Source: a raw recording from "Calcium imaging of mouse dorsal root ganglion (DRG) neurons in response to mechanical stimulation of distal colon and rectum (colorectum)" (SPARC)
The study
The authors harvest mouse colorectum with its spinal nerves and T12 to S1 DRGs, keep them in 32–34°C Krebs solution, and stimulate the colorectum mechanically (distension, mucosal shear) and then chemically, to characterize its afferents and locate them in the ganglia.

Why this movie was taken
It is one of many recordings in that survey, not chosen for its content. It shows an S1 DRG of mouse 20200923 (saline group; sex and age not given), ex vivo and still connected to the colorectum. VGLUT2 neurons express GCaMP6f (brighter when calcium rises). The file name indicates graded distension, steps from 15 to 60 mmHg; onset times are not recorded. Only a small share of neurons serve the colon. Left: widefield fluorescence, reduced in size. Right: same field, aligned, each spot's rise over baseline relative to its surroundings (white 12%), lightly smoothed; it hides field-wide changes, and focus shifts, movement or debris can light it up. Rings or crescents there during tissue shifts are probably dust. 175 frames, one in 7 of 1225, so brief events can be missed. No time stamps (complete recordings in this series last about 30–35 s); scale not recorded.

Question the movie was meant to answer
Do any neurons in this ganglion change their calcium signal during colorectal distension, and if so which, where and when?

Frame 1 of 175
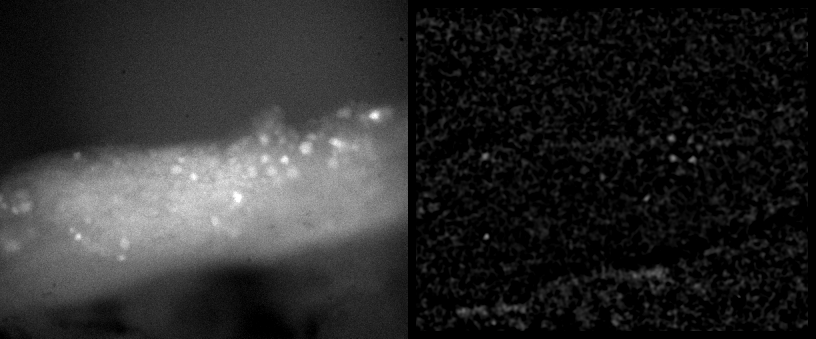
This sacral ganglion houses the cell bodies of pseudounipolar sensory neurons, each sending one axon branch to the periphery and another toward the spinal cord. S1 afferents reach the colorectum mainly through the pelvic nerve, where stretch of the gut wall opens mechanosensitive channels in their endings. Spikes travel up the axon and can invade the soma, opening voltage-gated calcium channels, so GCaMP6f in the VGLUT2 neurons should brighten within a fraction of a second and fade more slowly as calcium is cleared. Graded distension can therefore separate low-threshold from high-threshold afferents, although most neurons here probably serve skin, muscle or other pelvic organs and should stay silent.

The ganglion now looks largely at rest. Scattered round somata stand out from a diffuse glow of deeper cells and neurites, most densely along one margin, but their brightness alone may reflect reporter level, depth or resting calcium rather than firing. The rise-over-baseline map is mostly noise. A few weak points coincide with somata, too faint to call responses from one frame and possibly due to focus or a slightly higher starting signal; the faint band along the ganglion's opposite edge suggests slight tissue displacement.

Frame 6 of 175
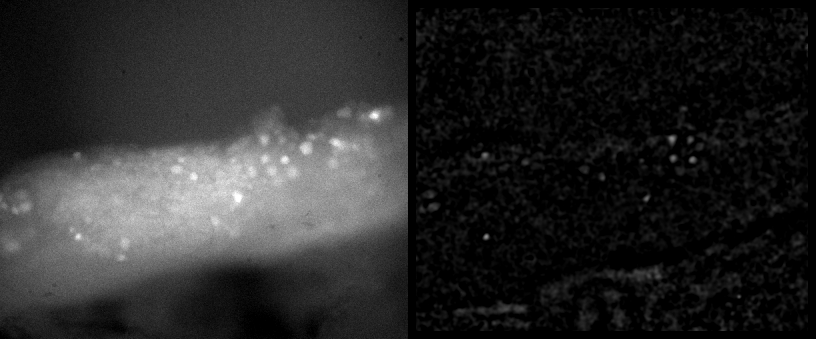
The ganglion stays at rest over this stretch, roughly the first second if the recording lasts the usual 30–35 s, and no neuron shows a new calcium rise. The same few somata stand slightly above baseline throughout: a small cluster near the crowded margin, one at the ganglion's edge and one deeper in the tissue. None climbs sharply or decays.

A single spike or short burst would probably give GCaMP6f a quick rise and a fall over several of these frames, so this steady plateau argues against fresh firing. It fits a small focus offset, early bleaching or a slightly higher resting calcium level, though steady low-rate firing cannot be excluded. The band along the far edge also persists, which supports the displacement reading for that region. Any colorectal afferents in view have either not yet been stretched or remain below threshold, making this a useful baseline for judging later responses.

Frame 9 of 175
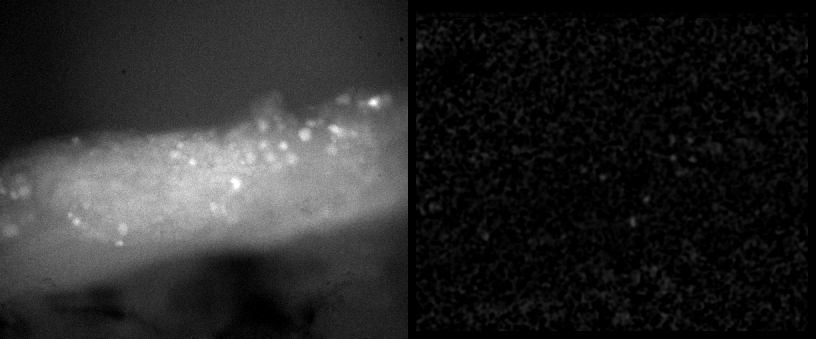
One neuron may now be starting a calcium rise. In the ganglion's interior, just deep to the brightest soma, a cell body that was barely distinguishable from the surrounding glow becomes visible beside a steadier neighbour in the latest frame, and a small new spot appears there on the rise map. If real, the quick, single-cell onset fits spikes invading the soma and opening calcium channels. It is still faint, so persistence or growth must separate it from a focus change.

Meanwhile the whole ganglion slides toward its crowded margin, slowly at first and then faster. Distension could be tugging on it through the attached nerves, but bath flow or handling could do the same, so this does not mark stimulus onset. The earlier weak elevations and the far-edge band fade together during this movement, which favours a shared position or focus offset over raised resting calcium or steady firing in those neurons.

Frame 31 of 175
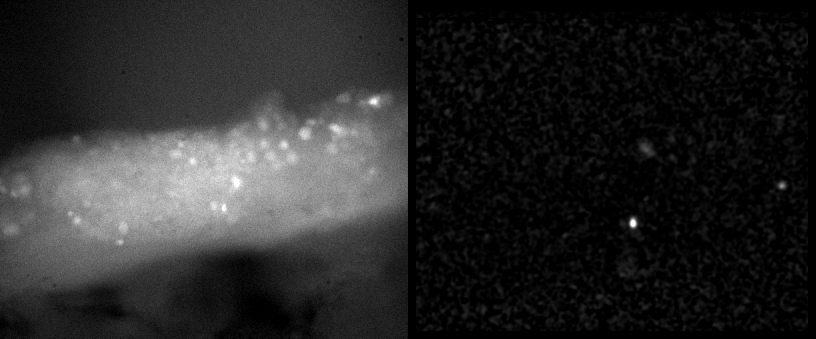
The candidate neuron is now clearly active. Its GCaMP6f signal climbs steeply within four frames (under a second at the usual recording length) and remains high for the rest of the interval, roughly 3–4 s. The soma becomes one of the brightest in the interior while its immediate neighbour barely changes, which rules against a focus shift. So long a plateau suggests repeated spikes reloading the soma with calcium faster than pumps and buffers clear it, as a slowly adapting stretch afferent would do during held distension. The ganglion also holds its shifted position throughout. Onset close to the tissue slide is suggestive, but ongoing spontaneous firing is possible, and the signal saturates at its centre, hiding any modest adaptation.

A second, smaller cell, apart from the crowded margin toward the ganglion's bright-tipped end, rises later and more weakly. It starts to climb near frame 14, about 1 s after the first cell, reaches a low plateau by about frame 21 and stays there. It may fire more sparsely, so that its calcium builds slowly, or need more stretch, though this remains tentative. A diffuse patch at the crowded margin comes and goes, which fits slight tissue movement better than firing.

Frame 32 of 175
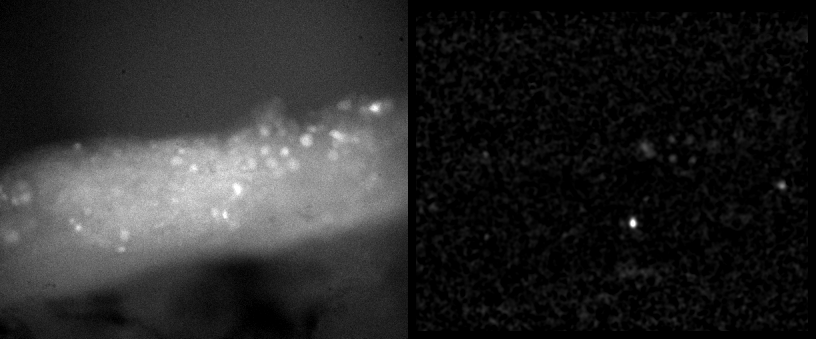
The ganglion lurches back away from its crowded margin within one sampled step, about 0.2 s at the usual recording length, while the active interior neuron stays bright beside its steady neighbour. Its elevated calcium outlasts the reversal, so its signal does not depend on tissue position. If the movement reflects colorectal pressure changing, this is too soon to expect the soma to clear its calcium; the movement could equally be bath flow or handling.

Several somata near the crowded margin gain small rises together in this same step. Shared afferent recruitment could do this, but simultaneous gains in adjacent cells during a jump, in cells that also stood slightly raised before the first slide, more likely mean they moved back into better focus. Only a rise that grows once the tissue settles would count as firing. The weaker cell toward the bright-tipped end stays modestly elevated, so its response remains tentative.

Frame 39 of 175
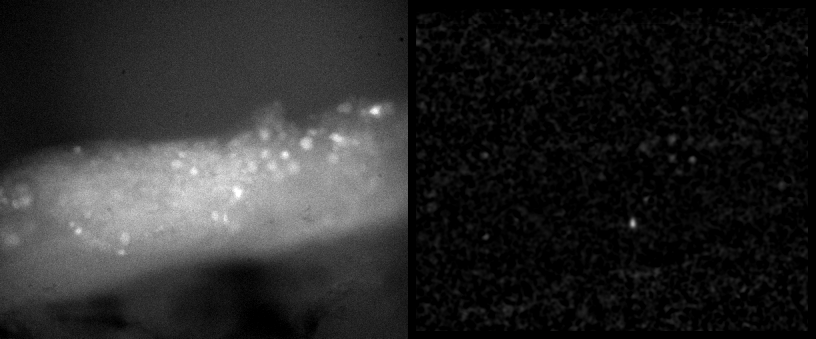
The active interior neuron has probably stopped firing, or nearly so, and is now clearing its calcium. Its soma dims step by step over roughly 1.3 s at the usual recording length, until it barely outshines its steady neighbour, though it remains above baseline. Such a smooth fall fits pumps and buffers removing calcium once spikes no longer replenish it, plus GCaMP6f's own unbinding time.

The weaker cell toward the bright-tipped end fades almost to background over the same period, reaching it sooner from its lower peak. Because both decays follow the ganglion's lurch back, while the tissue itself settles within a few frames, the two cells look like afferents sharing one stimulus that ended, probably a distension step being released. Without a pressure trace, that remains inference.

The small somata near the crowded margin stay faintly elevated without growing. They and the far-edge band resemble the opening pattern, which supports a position or focus offset restored by the tissue's return rather than recruitment.

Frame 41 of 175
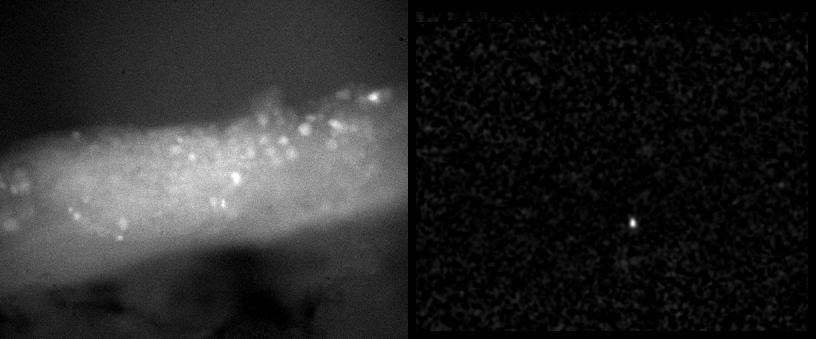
The interior neuron has probably started firing again before fully clearing its calcium from the first episode. Its soma reverses from fading to brightening over two sampled steps, about 0.4 s at the usual recording length, while its immediate neighbour stays unchanged. That speed fits new spikes reopening calcium channels in the soma, adding to the remaining calcium.

The rise accompanies a second abrupt slide of the ganglion toward its crowded margin, the same direction as before the first response. This repeated pairing strengthens the idea that distension both tugs the tissue and excites this afferent, probably now at another pressure step, although the pressure is unknown. Local nerve traction exciting the cell directly also remains possible.

The somata near the crowded margin lose their faint rises as the tissue moves, again supporting a position or focus offset. The weaker cell toward the bright-tipped end remains near background, with no clear second response yet.

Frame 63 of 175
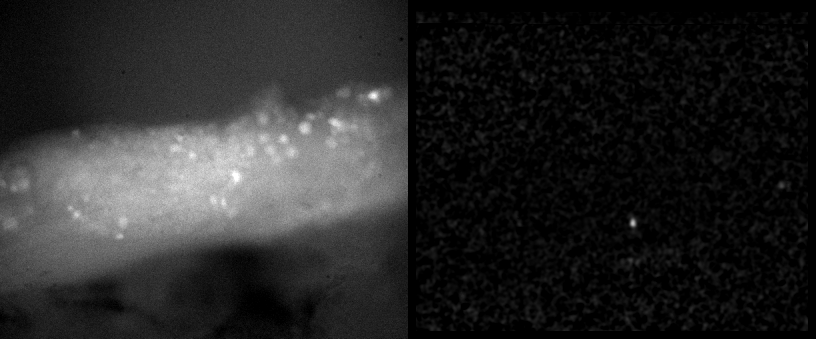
The interior neuron completes a second calcium response and is now past its peak. Its soma climbs back to a bright, slightly sagging plateau that lasts about 3 s at the usual recording length, then dims from about frame 58 while its neighbour stays steady. This time the ganglion holds its shifted position with no lurch back, so the fall does not need tissue release. The neuron is probably firing less, perhaps by adapting to maintained stretch as the gut wall relaxes or its ending accommodates. A pressure drop that did not move the ganglion remains possible.

The weaker cell toward the bright-tipped end also responds again. It rises near frame 45, about 1 s after the slide, strengthens slightly around frames 55–60 and then weakens. This repeat makes a real, weakly activated neuron more likely. It outlasts the interior cell's plateau and was already active in the first episode, so its lag and slow build fit gradual calcium loading by sparse spikes at least as well as a higher threshold. No other soma shows a sustained rise.

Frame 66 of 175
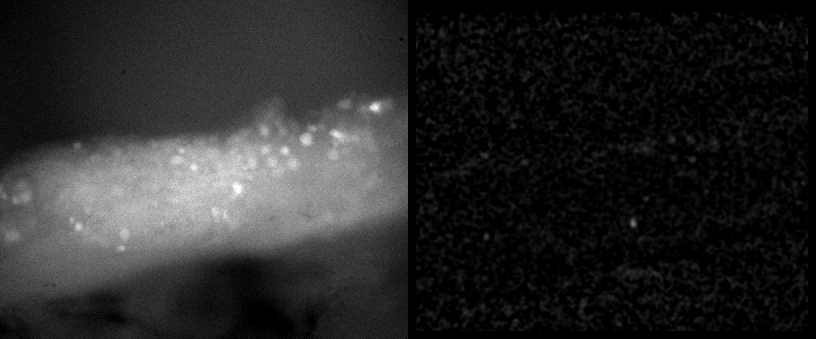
The interior neuron goes on clearing its calcium, and the ganglion now returns to its earlier position, moving away from the crowded margin mostly between frames 64 and 65. The soma fades steadily until it is about as bright as its steady neighbour, with only a modest rise left on the map. The weaker cell toward the bright-tipped end drops into background over the same steps.

The order differs from the first response, when the interior neuron was still bright as the tissue lurched back. This time its decline began about 1 s before the return, at the usual recording length. Firing therefore probably waned during the held position, by adaptation or a gradual pressure loss, and the return may mark release of the remaining stretch. Bath movement could still explain the shift.

The faint rises near the crowded margin and in one deeper soma reappear with the return, a third match between position and these signals, so they look like focus rather than firing.

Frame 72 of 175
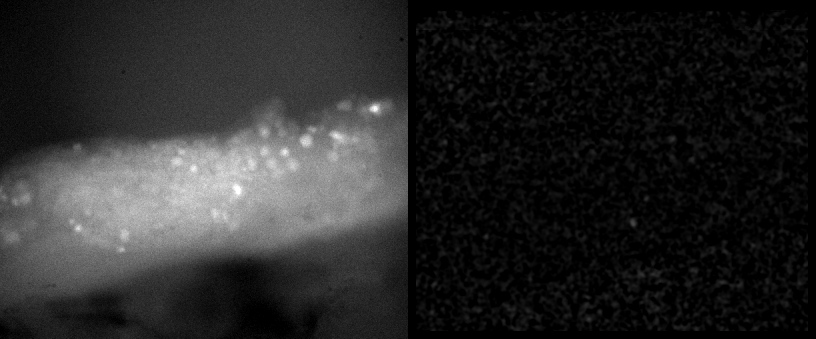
The interior neuron clears more of the calcium from its second response, but not all of it. Its rise above baseline keeps shrinking until about frame 70, then levels off at roughly a third of its first peak, and its soma now looks dimmer than its steady neighbour. The gradual approach, about 1 s at the usual recording length, fits pumps and buffers removing calcium with few new spikes. The leftover could be a slow clearance tail, as when mitochondria return calcium they took up, or sparse continued firing. The weaker cell toward the bright-tipped end stays in background, so it shows no ongoing activity with the tissue near its resting position.

The ganglion settles slightly farther from its crowded margin, then shifts back a little in frame 72. The faint rises near that margin and along the far edge persist until then and weaken together, again tracking position. Similar slides toward this margin accompanied both earlier responses, so this may begin another pressure step, but neither cell has yet brightened.

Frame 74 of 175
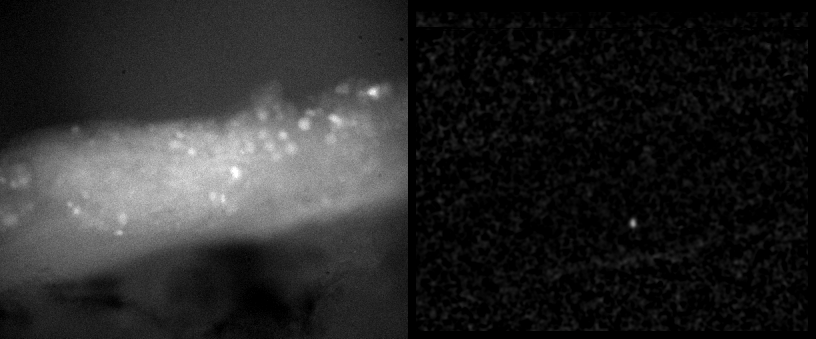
The interior neuron is starting a third calcium response, so spikes are probably invading its soma again. It gains brightness over two sampled steps, about 0.4 s at the usual recording length, and by frame 74 outshines its immediate neighbour, which stays steady. Calcium entry is again outpacing clearance, adding to the remnant left from the second response.

The ganglion jumps toward its crowded margin mainly between frames 72 and 73, then almost stops, while the soma keeps brightening. A third pairing of this slide with a rise makes chance spontaneous firing less likely. The tissue also travels farther with each slide, as growing pressure steps would predict. It still cannot separate gut stretch from traction on the nerve, and the pressure is unknown.

The weaker cell toward the bright-tipped end shows no clear rise yet, consistent with its later onset before. The crowded-margin somata lose their faint rises, as expected of a position effect, and the thin arc along the far edge probably marks the displaced tissue boundary.

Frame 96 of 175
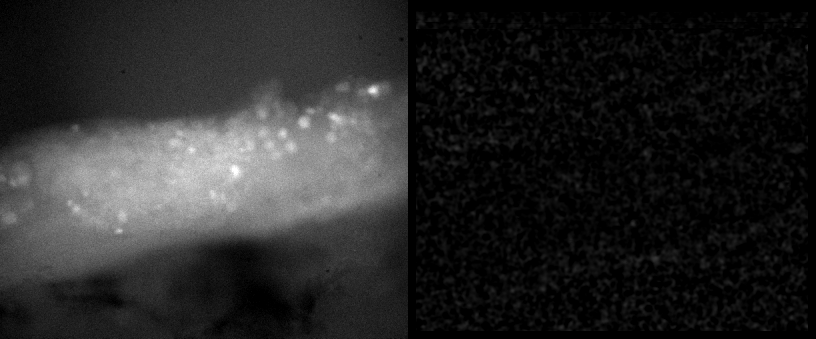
The interior neuron completes its third calcium response. It holds a plateau from about frame 75, sagging slightly through frames 85–87, and by frames 89–96 falls back to the level it had before this step, while its neighbour stays steady. The ganglion does not return to rest; it creeps slightly farther toward its crowded margin. As in the second response, firing therefore probably wanes through adaptation or a pressure drop that leaves the tissue displaced. Recovery without a return also argues against displacement itself producing the signal. The rise is smaller than the first two.

The weaker cell toward the bright-tipped end begins to rise near frame 78, is strongest around frames 84–88, then weakens to a low remnant by frame 96. Late activity in all three episodes makes it a more convincing responder. Its lag of about 1 s after the slide is similar each time and is too long for conduction delay over a short nerve. It more likely reflects gradual loading of the gut wall or sparse spikes building calcium; a higher threshold is possible, but the cell already joined in with the smallest displacement. No other soma joins in.

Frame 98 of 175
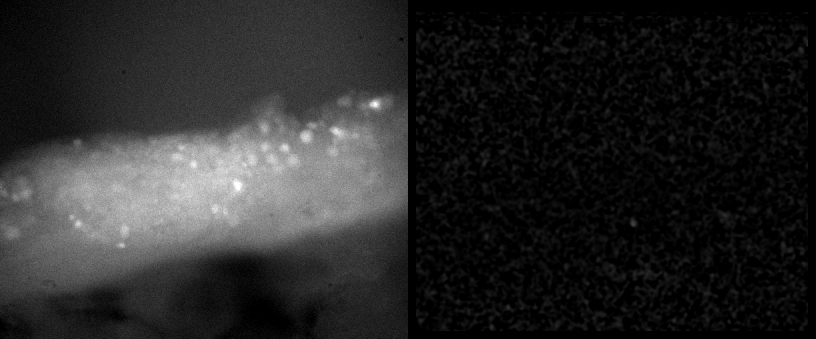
The interior neuron shows no clear new firing. A very weak gain appears in its soma over two sampled steps, about 0.4 s at the usual recording length, on top of the calcium remnant left from its third response, while its immediate neighbour changes little. The gain is far smaller than in the earlier responses and only just above noise.

The ganglion meanwhile moves back from its crowded margin, in two similar steps, without showing that it has settled. The earlier rises began with slides toward that margin, so a true response now would weaken the idea that traction in that direction excites the cell. Unloading the gut could evoke a brief discharge, but the crowded-margin somata and the deeper bright soma brighten slightly in the same steps. The return therefore more likely brings a dim calcium remnant into better focus. The weaker cell toward the bright-tipped end falls to background.

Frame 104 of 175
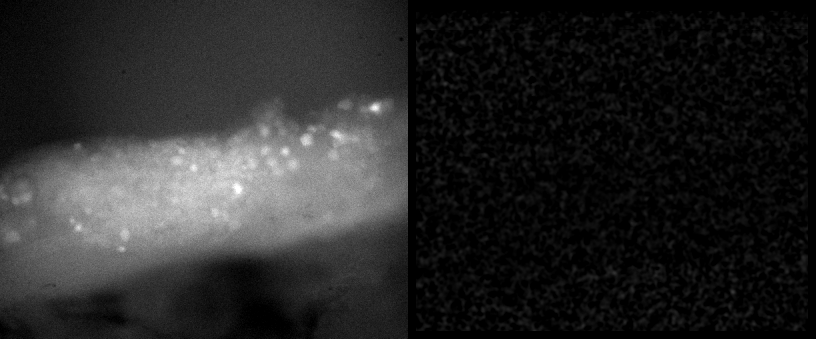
The interior neuron lets its small gain fade without building into a fourth response. Its soma is still slightly raised in frame 99 and weakens over the next few steps, about 1 s at the usual recording length, while its neighbour stays steady. It does not reach its starting darkness: a dim remnant, about a quarter of its first peak, is still present by frame 104. Slow clearance of leftover calcium fits this best, although a few spikes cannot be excluded.

The ganglion finishes most of its return from the crowded margin by about frame 101, then creeps. Faint rises near that margin come back by frame 98–99 and hold through frame 104, as they did after the earlier returns, so they again track position. The interior soma dims while they persist, so its decline is not a focus effect.

Return of the tissue therefore evokes no sustained discharge, as expected of an afferent driven by loading rather than release, though pressure is unknown. The weaker cell toward the bright-tipped end also stays silent.

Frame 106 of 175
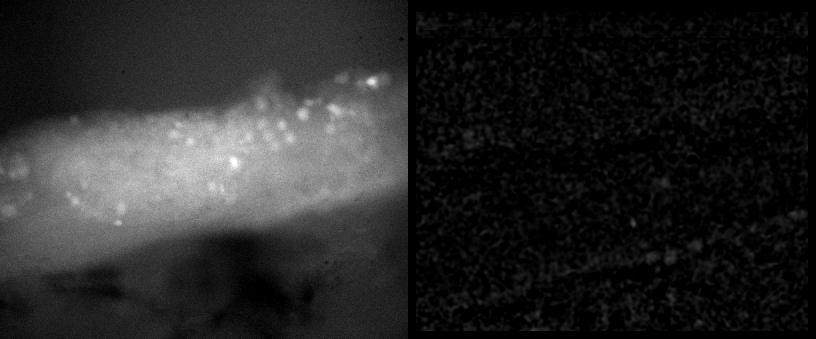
The interior neuron is probably beginning a fourth calcium response. Its soma is dim in frame 105, then stands out in frame 106 as a small bright body beside its steady neighbour, with a matching compact spot on the rise map. Spikes are likely entering the soma again and opening calcium channels, adding to a dim remnant left from the earlier responses. It is still weak and rests on one sampled step.

The ganglion slides toward its crowded margin just before, mostly between frames 104 and 105 and less by 106. This slide carries it farther than any earlier one. It is the fourth pairing of such a slide with a rise in this cell, whereas the return evoked no sustained discharge. Four slides of growing size fit rising distension steps and an afferent excited by loading, though nerve traction remains possible. The far-edge band and its blobs fit displaced tissue. The weaker cell toward the bright-tipped end shows no clear rise, as expected from its earlier lag.

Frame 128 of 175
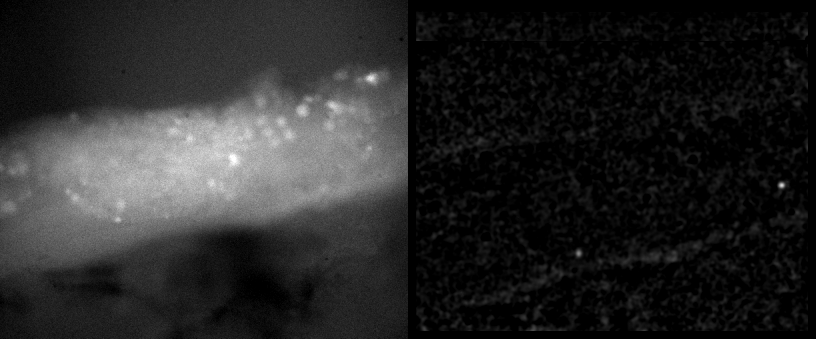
Activity in the ganglion is shifting from one neuron to others. The interior neuron's fourth response stays small: its soma peaks near frame 107 and is back at its pre-step level by about frame 113, so it probably fired only a few spikes. Its rises have shrunk step by step although the tissue was displaced farther each time. Its endings may be desensitizing with repeated stretch; slight defocus at the larger displacement can explain only part of this, since its neighbour loses little contrast.

As it fades, the soma toward the bright-tipped end, the cell previously called weaker, begins a rise near frame 109, again about 1 s after the slide. Its calcium builds until it stands out clearly in the tissue around frame 127, more than 3 s later at the usual recording length. This is its most convincing response, so "weaker" no longer fits. Growth without another large tissue shift suggests sustained spiking outpacing calcium clearance. It answered the smaller displacements too, so it looks more like a graded afferent that fires most at the strongest stretch than one with a high threshold, although pressure is unknown.

In frame 128 another small soma brightens near the far edge. It lies apart from the edge band, has a faint match in the raw image and was absent at frame 124. It may be a newly recruited afferent, but needs to persist.

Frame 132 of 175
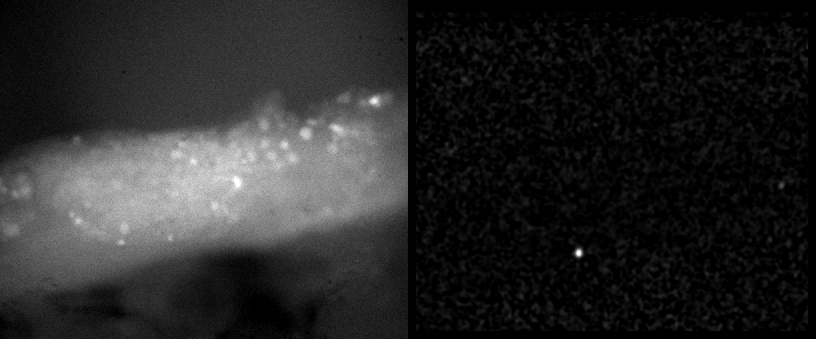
A third neuron is probably being recruited as the one toward the bright-tipped end falls silent. The small soma near the far edge, only faintly raised at frame 128, persists and grows stronger through frame 132, about 0.8 s later at the usual recording length. Spikes are probably adding calcium there faster than it is cleared, while larger somata beside it stay steady. The neuron toward the bright-tipped end dims progressively to a faint remnant, as expected when firing stops and pumps take over.

The ganglion returns from its crowded margin mainly between frames 129 and 130, then slows. The new cell's rise began before this and continues as movement nearly stops, so focus alone explains it poorly, although the jump may have sharpened it. A high-threshold afferent recruited late in the stretch is possible, but its growth during apparent release fits that less well; a discharge enhanced by unloading or spontaneous firing remains possible. The interior neuron stays quiet.

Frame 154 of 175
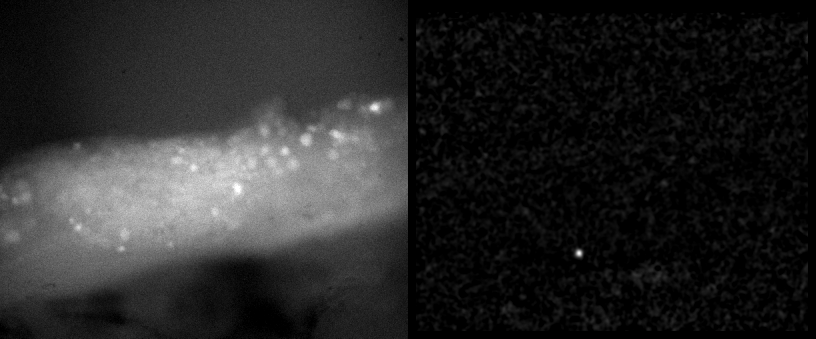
The small neuron near the far edge fires hardest after the ganglion's return, then begins to recover. Its GCaMP6f signal keeps climbing to a peak around frames 139–143, 1.5–2 s into this interval at the usual recording length. It then dims from about frame 144, slowly at first and faster after frame 151, until its soma is faint in frame 154, though still clearly raised on the map. Larger somata nearby stay steady, so this was a single-cell calcium rise, probably from repeated spikes followed by clearance as firing slowed.

The ganglion only drifts slowly away from its crowded margin until about frame 143, then holds still while the signal falls, so focus cannot explain the decay. Peaking well after apparent release argues against a simple high-threshold stretch response. A delayed after-discharge to the strongest stretch, a contraction of the emptied colorectum or a spontaneous burst fits better, and one episode here cannot choose among them.

The neuron toward the bright-tipped end loses its last remnant by about frame 143. The interior neuron gains nothing new and slowly clears its own leftover calcium, consistent with both being driven by loading.

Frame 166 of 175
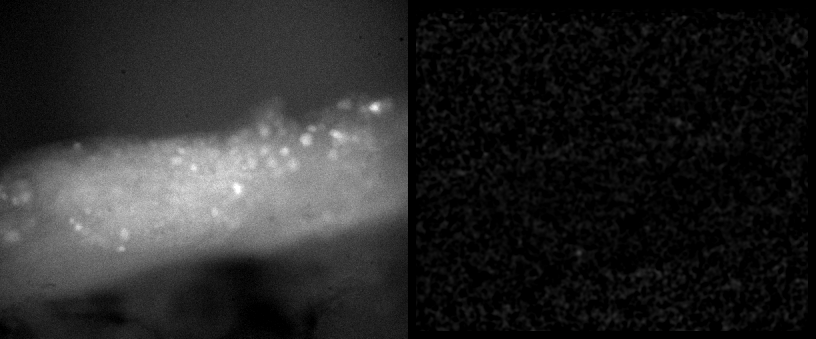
The small neuron near the far edge has nearly finished clearing its calcium, so its firing has probably stopped or become very sparse. Its rise shrinks without rebounding, faster until about frame 160 and then along a shallow tail. By frame 166 only a trace remains on the map, and the soma has sunk back into the surrounding glow. The ganglion stays almost still and larger somata nearby keep their brightness, so this is recovery in one cell.

From its peak the signal halves in about 2 s and needs more than 4 s to become a trace, at the usual recording length. The interior neuron halved slightly faster after its first response, in about 1.5 s, and it too kept a slow remnant, so a long tail is not peculiar to this cell. It may mean spiking that tapered off, or slow release of calcium taken up by mitochondria during a heavy burst.

The interior neuron and the one toward the bright-tipped end stay silent. With no new slide of the tissue, this fits an unloaded gut.

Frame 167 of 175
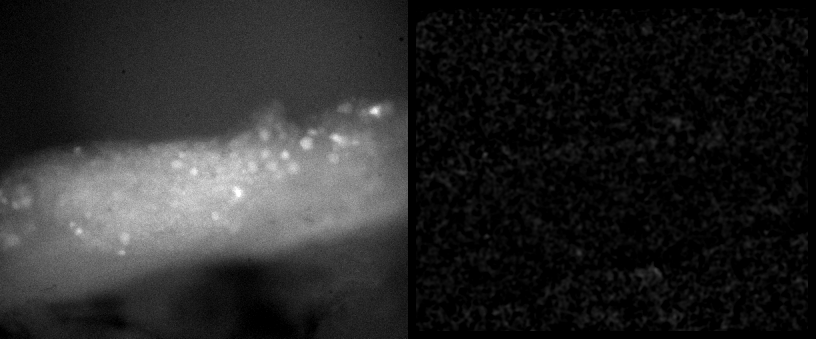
No neuron fires as the ganglion abruptly shifts again. The whole tissue moves a short way in one sampled step, about 0.2 s at the usual recording length, with its somata moving together, so nerve tension, bath flow or handling has probably changed. The direction is away from the crowded margin, opposite to the slides that preceded the interior neuron's responses, and carries the tissue closer to where it began; the step is only about a quarter of the first of those slides.

The interior neuron stays in the surrounding glow and the neuron toward the bright-tipped end also remains quiet. Their silence fits excitation by loading rather than by any movement, but so small a shift is a weak test, one step may be too early to exclude a slower response, and pressure is unknown. The small neuron near the far edge keeps only its faint remnant, with no rebound.

A diffuse patch appears on the rise map along the far edge, where the tissue meets dark background. It has no matching soma, so it fits displaced tissue rather than calcium entry.

